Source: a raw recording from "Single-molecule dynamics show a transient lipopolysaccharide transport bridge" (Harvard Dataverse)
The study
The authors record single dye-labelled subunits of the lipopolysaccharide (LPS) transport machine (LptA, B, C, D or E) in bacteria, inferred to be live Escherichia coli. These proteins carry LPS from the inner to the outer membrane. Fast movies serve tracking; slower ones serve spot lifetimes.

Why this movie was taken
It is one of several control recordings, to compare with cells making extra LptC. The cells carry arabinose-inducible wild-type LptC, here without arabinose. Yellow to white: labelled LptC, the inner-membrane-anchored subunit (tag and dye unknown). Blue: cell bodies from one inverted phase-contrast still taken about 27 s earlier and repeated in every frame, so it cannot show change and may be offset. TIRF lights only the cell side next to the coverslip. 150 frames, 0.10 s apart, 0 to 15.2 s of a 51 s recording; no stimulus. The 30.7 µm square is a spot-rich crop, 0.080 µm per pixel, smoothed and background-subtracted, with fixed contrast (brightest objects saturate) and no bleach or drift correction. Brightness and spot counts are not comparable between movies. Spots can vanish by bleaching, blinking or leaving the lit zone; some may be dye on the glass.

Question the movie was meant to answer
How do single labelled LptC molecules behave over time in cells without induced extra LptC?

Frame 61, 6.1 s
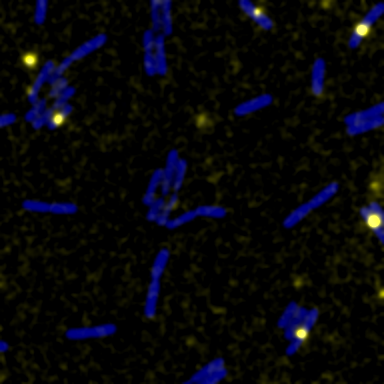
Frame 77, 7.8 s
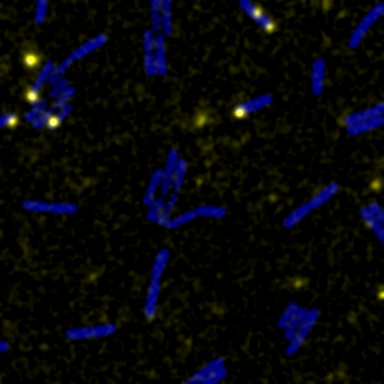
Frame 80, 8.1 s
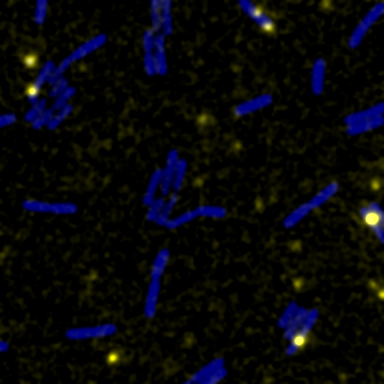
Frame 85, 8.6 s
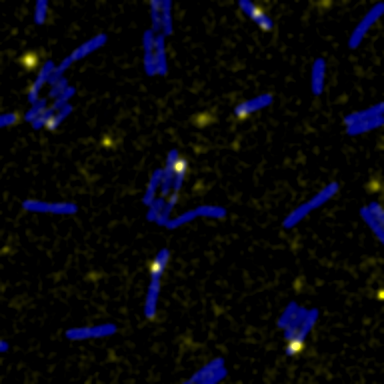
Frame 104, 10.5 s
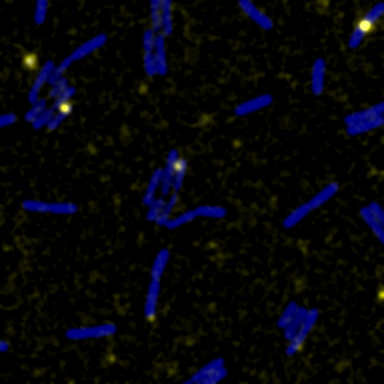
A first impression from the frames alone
A still and a mobile LptC signal coexist for about 3 s in one cell. The inner signal stays within about 0.1 µm from 6.0 to 9.4 s (about 0.05 µm for much of that time), as still as dye off the cells. The other signal on the same rod shifts 0.1-0.3 µm between many frames. Sharing one cell and one set of exposures rules out stage drift, focus or the state of the cell as the cause of the difference. One LptC joined through LptA to an immobile LptD, with another outside a bridge, would look like this (inference). The hold fades in place, so more than 3 s is only a minimum. Dye stuck to the glass under the cell remains the main alternative.

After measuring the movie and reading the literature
One transporter signal holds still while another moves
In one bacterium, one labelled signal of a lipid-transport protein stayed still for about 3.5 seconds while another near the cell end kept shifting, but the recording cannot tell whether the still one was in a transport bridge, held by something else, or stuck to the glass.

What cannot be tested comes first. To say that a still LptC is joined through LptA to LptD one needs an LptD label or a cell without that link, and neither was available. The count is one event in one cell.

LptC sits in the inner membrane and should diffuse until something holds it. In the rod at the top of this movie, one signal scatters by only 24 nm from frame 60 to 94, with a 95% radius of 68 nm. A molecule diffusing at the speed of its neighbour never stayed within 201 nm in 20,000 simulations. In the same exposures a brighter signal near the pole takes steps of 142 nm (median), in two bouts covering at most 23 of the 35 frames. Drift, focus or repeated frames cannot do this, and neither can smoothing or enlargement. The observation stands.

Two features went unreported. The hold begins where two mobile signals meet: they lie side by side for four frames, then one disappears and the still one is left. Its end is dimmer and displaced 0.14 µm, more than resampling gives. The meeting is suggestive but not a rule: 1 of 47 close encounters in this movie, and 8 of 174 in five movies, had a hold beginning near them. The hold also has only about half the flux of a mobile signal, so hand-over is unproven.

Is it biology or dye on glass? Off-cell dye is equally still, and without brightness matching holds are as frequent per area on glass as on cells here, which is the first reader's own refutation criterion. With bright spots only, the uninduced movies give 4 new holds on cells and none on glass. That threshold was chosen afterwards, and their glass has no bright long tracks to compare. Over all five outlined movies the numbers are 5 on cells and 3 on glass. Glass remains a serious rival at about 28%. Against it stands mainly the timing of one onset.

The best reading is a temporary immobilisation in the envelope (about 55%), with a bridge as one possible cause (about 35% overall). Holds are present in every movie opened, but the claim about one still and one moving LptC in a cell reaches no further than this rod.

The source paper was not open. Its title announces transient bridges from single-molecule dynamics, and the nearest paper I opened, PMC12498426, cites it for bridge lifetime in vivo. Still and moving molecules in one cell follow from that. What is left is a clear illustration, hence the low score.

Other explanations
Dye stuck to glass under or beside the cell (about 28%): stillness is no better than glass dye; the spot lies toward the upper edge of the outline; ignoring brightness, holds in the main movie are as common per area on glass (12 in 0.80 of the field) as on cells (2 in 0.128), which meets the reader's own refutation criterion; other8 also has bright off-cell holds, some 6-10 px from its outline. Against: timing of onset, in a single event.
LptC held by something other than a bridge, for example a patch, an aggregate or a division site (about 17%): untested.
Two dim emitters superposed during the hold: possible, given the residual at frames 95-99; it changes molecule number, not stillness.
Stage drift, focus or repeated frames: excluded by the moving second signal in the same frames.
Processing: smoothing and 2x enlargement correlate noise but cannot hold one spot still while moving another; no time averaging was applied to the frames. Clipping distorts the bright signals' flux and may enlarge their fit error, yet not to 142 nm steps (inference). The spot-rich crop and 15 s excerpt bias frequency and cut context, so no rate is claimed. The phase still is about 27 s old and may be offset, so mid-cell position is approximate.

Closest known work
Nearest paper opened: PMC12498426 (passages read), in vitro NMR of LptC-LptB2FG. Same: treats the Lpt bridge as transient and cites in vivo lifetime. Differs: no tracking of its own. What is left as new: only one clear same-cell example.
PMC10842706 (the source): tried, not open; same data, transient bridges by its title.
PMC12738788: passages read; P. aeruginosa structures, no tracking found.
PMC13742822: opened for search words, no match; structure of the LptC-LptH junction.
PMC8727689: not opened, abstract opening only; LPS-dependent stability of the Lpt complex, bulk work.

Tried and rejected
Encounters as a cause of holds: 1 of 47 in the main movie, 8 of 174 in all, rejected as general. Brightness-matched area test as proof against glass: rejected, post hoc and with no bright glass tracks in the uninduced movies; my earlier chance of 0.002 is withdrawn. Holds per area without brightness matching: equal on cells and glass in main and other8, more on cells in other2, other3 and other5. Induced versus uninduced: too few holds. Counting molecules from flux: rejected, because bright peaks are clipped. Rows labelled 'glass bright' and 'off' in a check used wrong coordinates and are discarded; a check replaces them.

